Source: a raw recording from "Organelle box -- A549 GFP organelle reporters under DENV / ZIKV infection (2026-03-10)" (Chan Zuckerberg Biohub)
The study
Live A549 human lung adenocarcinoma cells, each well carrying one GFP-tagged organelle marker (NPM1, H2BC21, ACTB, SLC3A2 or G3BP1), were imaged in 3D on a spinning-disk confocal in two uninfected control wells, a Dengue-virus well and a Zika-virus well.

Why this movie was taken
It is one of 16 fields of the G3BP1 Zika well, part of a collection following organelle reporters during infection; it was not chosen for what it shows. Left panel: GFP-tagged G3BP1, a marker for stress granules, as a maximum projection that may not span the cells' whole depth, shown with gamma 0.7; the brightest parts can saturate. Right panel: label-free phase of the same field, one plane, reconstructed from brightfield. Scale 0.353 µm per pixel. There are only 4 frames, at 0, 6, 12 and 18 h after the first; virus was added a few hours before filming, exact delay and dose not given. No channel reports which cells are infected. Cells can move, divide or detach unseen between frames. No correction for bleaching, drift or focus was added. Fields of one well may overlap and are not independent replicates.

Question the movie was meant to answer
Does the amount or distribution of G3BP1 in the cells, or their shape and number, change over 18 h in a well given Zika virus, and if so when and in which cells?

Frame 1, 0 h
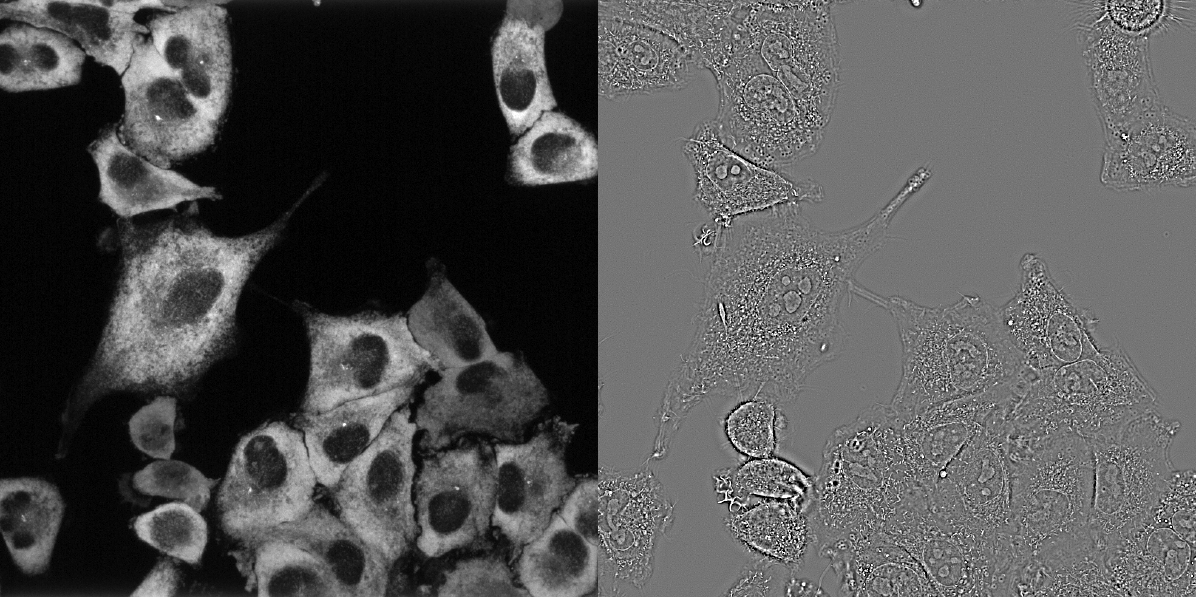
These A549 lung carcinoma cells carry GFP-tagged G3BP1, an RNA-binding protein that normally stays dispersed in the cytoplasm. When stress halts translation initiation, for instance after PKR senses double-stranded RNA and phosphorylates eIF2α, untranslated mRNA accumulates and G3BP1 condenses with it into stress granules. Zika virus copies its RNA on remodelled ER membranes; in other work it often restrains granule assembly and recruits G3BP1 to support replication. So infection could produce granules, redistribute G3BP1 without them, or leave it apparently unchanged.

At this point, a few hours after virus addition, the cells look largely unstressed by this marker: G3BP1 fills the cytoplasm and is mostly excluded from the nuclei, with no cell showing the many bright granules of a strong stress response. Several cells hold one or two small bright foci close to the nucleus, which could be small condensates or another local accumulation. Reporter level differs between neighbours, probably through expression and cell thickness, so brightness cannot identify infected cells.

Most cells are attached and spread, many packed in an epithelial-like island, while one very large cell extends long processes into open space. Three compact, refractile cells beside it may be dividing, weakly attached or unwell; one frame cannot distinguish these.

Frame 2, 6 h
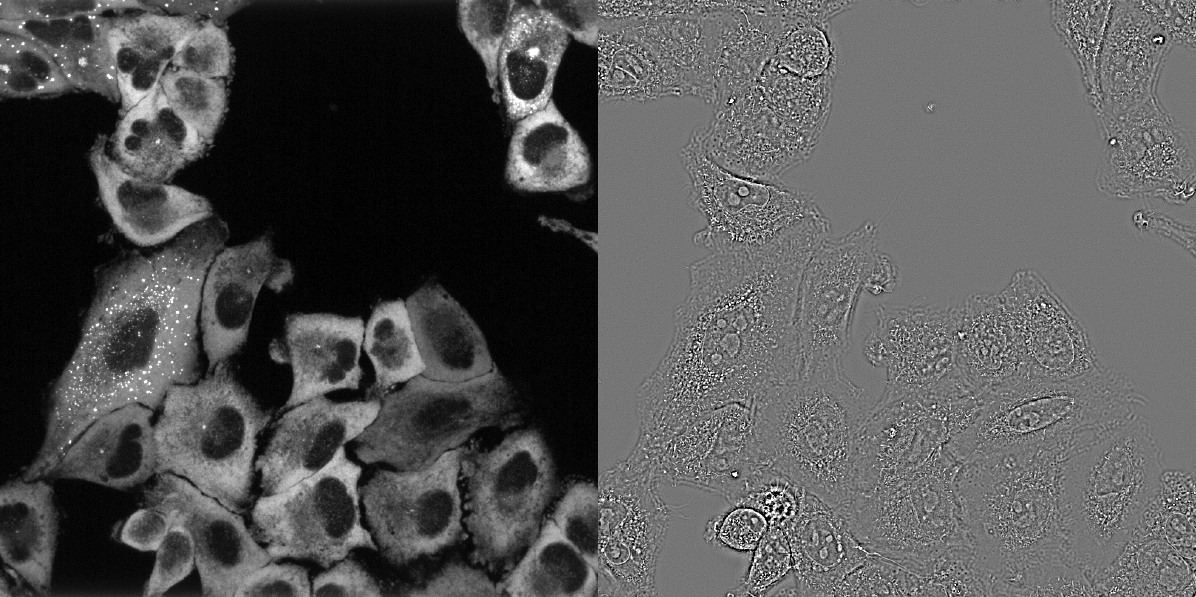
G3BP1 condensation has switched on in a minority of cells. The large spread cell, diffuse at 0 h, now carries about a hundred or more compact G3BP1 foci around its nucleus. Its remaining cytoplasmic pool looks smoother and dimmer, as expected if G3BP1 moved from the dispersed pool into condensates. Several cells at the upper-left edge and one in the upper-right group also have multiple foci, some with a larger lumpy patch beside the nucleus. These may be stress granules, built when PKR stalls translation initiation. In other work, however, A549 cells sensing double-stranded RNA mostly activate RNase L and assemble smaller, rounder G3BP1-positive bodies that need neither PKR nor G3BP1 (PMC10830107, PMC7008361). G3BP1 alone cannot separate the two.

Immediate neighbours in the same medium keep diffuse G3BP1, so a cell-intrinsic trigger is likelier than a well-wide stress. Viral RNA sensed by either pathway is a good candidate, but infection is unmarked and other stresses remain possible. The single juxtanuclear foci persist in granule-free cells and also occur in this experiment's uninfected wells, so they are probably not an early stage of this response.

The granule-bearing large cell stays attached, though its long process toward open space is gone, and the island now reaches it. Fewer compact cells remain; some probably spread.

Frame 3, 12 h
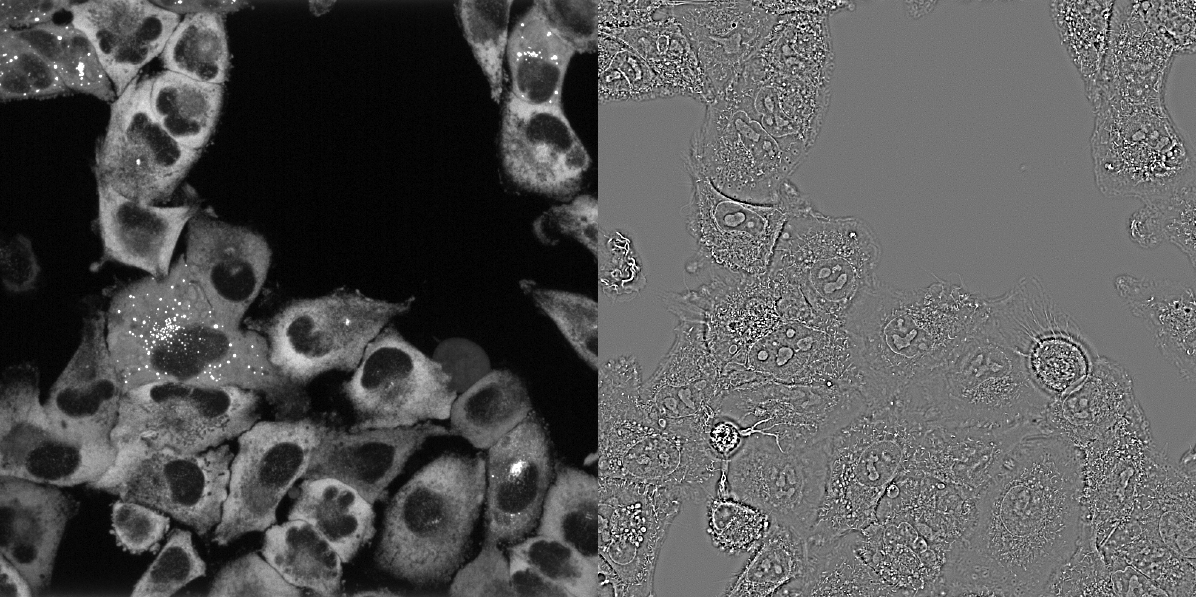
The condensate response is persisting and consolidating in the cells that already had it, with little spread through the island. What is probably the same large cell still carries foci, but about a third fewer and crowded on one side of its nucleus, and the cell covers less area. The total G3BP1 signal held in its foci is nearly unchanged, which fits small condensates merging rather than dissolving. The upper-right cell likewise has fewer, larger foci and no longer shows its big patch. At the upper left, scattered foci remain and a lumpy patch has become a bright clump. Fusion and transport along microtubules toward the cell centre would explain this, though condensates could also have dissolved and re-formed between frames.

Most neighbours keep diffuse G3BP1. One lower-right cell has a bright juxtanuclear patch with small foci, perhaps a new responder. Several granule-free cells have indented or lobed nuclei curving around a juxtanuclear zone, some already at 6 h. In other work the mature Zika replication compartment bends the nucleus into a bean shape (PMC8699624), so these cells might be infected with granules suppressed. But kidney-shaped and lobed A549 nuclei are also common in this experiment's uninfected wells, so nuclear shape alone does not mark infection.

One cell has rounded up on retraction fibres, either for mitosis or because it is detaching.

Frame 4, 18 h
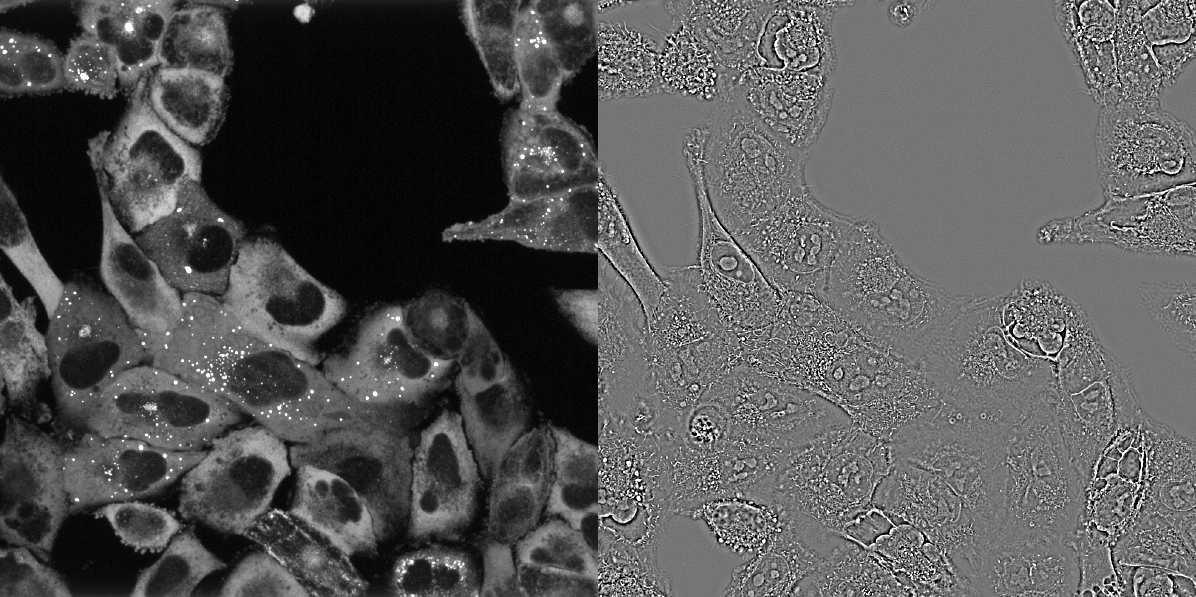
G3BP1 condensation has now spread to several more cells, and some cells show the first clear damage. The large cell keeps its foci, without clear further coarsening, while cells bordering it to the left, below, above and right, diffuse at 12 h, now carry scattered foci or a few large ones. In several, the remaining cytoplasmic G3BP1 looks smoother and dimmer, consistent with recruitment into condensates. Cells near the right, upper and lower edges also show foci. The clustering could reflect virus passing to neighbours or staggered initial infections. Many cells stay granule-free.

One new responder had a deeply indented nucleus before granules appeared, and a textured G3BP1 patch now sits in that notch; its left-hand neighbour holds a similar patch without a notch. Such patches might mark a replication or centrosomal zone, but another cell with a notched nucleus remains diffuse.

Several cells now contain bold, curved boundaries in phase, like large vacuoles, with G3BP1 dim or pushed into thin strands between them. One lies where the lower-right cell with the bright patch stood at 12 h, so that cell may have lost its condensates as it vacuolated, if it is the same cell. Zika can drive ER-derived vacuolation and paraptosis-like death in other cells (PMC6971992), which would fit, but neither membrane origin nor infection is shown here. Cell loss is not widespread.

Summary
G3BP1 is dispersed through the cytoplasm until stress or viral RNA sensing drives it into RNA-protein condensates. At 0 h these A549 cells held mostly diffuse G3BP1, apart from one or two small foci in some cells, which uninfected cells also have. By 6 h a minority had assembled many foci, most strikingly the large spread cell and cells at the upper left and upper right, while their neighbours stayed diffuse. At 12 h the probable same large cell kept about a third fewer foci, more clustered but holding a similar total signal, consistent with fusion, or with dissolution and re-formation between frames. By 18 h cells on several sides of the large cell, and others near the field's edges, had become positive, and several cells contained vacuole-like boundaries.

This cell-by-cell onset suits an internal trigger better than a uniform stress in the medium. The foci could be stress granules made after PKR stalls translation, or RNase L-dependent bodies, which also contain G3BP1 and are the usual response of A549 cells to double-stranded RNA (PMC10830107, PMC7008361). Infection, PKR and RNase L were not measured. Cells meanwhile moved and filled open space without widespread loss. Six-hour gaps make some identities uncertain.

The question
Largely answered for distribution, not for cause. Foci are absent or minimal at 0 h, strong in a few cells at 6 h, retained and clustered at 12 h, and present in more cells at 18 h; many cells remain diffuse throughout. Two other fields of the Zika well also gained foci, by 6 or 12 h, whereas three fields from the two uninfected wells showed no cell with such foci at any time. The change therefore goes with the Zika well, but fields of one well are not independent replicates and no marker shows which cells are infected. In other work eIF2α phosphorylation in Zika-infected A549 cells depends on PKR, rises after 12 h and peaks at 24 h of infection (PMC10653888), which broadly fits the later responders if the foci are stress granules. Total G3BP1 cannot be judged: typical cell brightness fell by about 24% here and by 14 to 19% in the uninfected fields, so bleaching, spreading or crowding explains much of it, and saturation hides part of the condensed signal. The large cell shortens its processes and covers less area, and the field becomes more crowded as uninfected fields do, but migration and division cannot be separated.

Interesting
1. The large cell carries foci at 6, 12 and 18 h while remaining attached. This could be sustained translation arrest with stress granules, lasting RNase L activity, or repeated assembly cycles. Persistence is fairly secure if it is one cell; the mechanism is unknown. Imaging every few minutes in PKR-knockout and RNase L-knockout reporter cells, with a puromycin translation assay and PABPC1 recovery after bleaching, would separate them.

2. Several nuclei are notched around a juxtanuclear zone, and at 18 h one notch holds a textured G3BP1 patch. It might be a replication compartment, which bends nuclei into a bean shape in other Zika-infected cells (PMC8699624), or a centrosomal accumulation. Confidence is low, because lobed nuclei also occur at 0 h and in the uninfected wells, and a similar patch appears in a cell without a notch. Staining for dsRNA, NS3 and pericentrin, compared with uninfected wells, would separate these.

3. At 18 h several cells show bold, curved phase boundaries, like large vacuoles, with G3BP1 dim or confined between them. Such boundaries also increased from 6 to 18 h in two other Zika fields but not consistently in the uninfected ones. Zika causes ER-derived vacuolation and paraptosis-like death in other cells (PMC6971992). Confidence is moderate that this damage goes with the Zika well and low for its origin, since retraction or overlap could contribute; an ER marker with a membrane dye in 3D would decide.

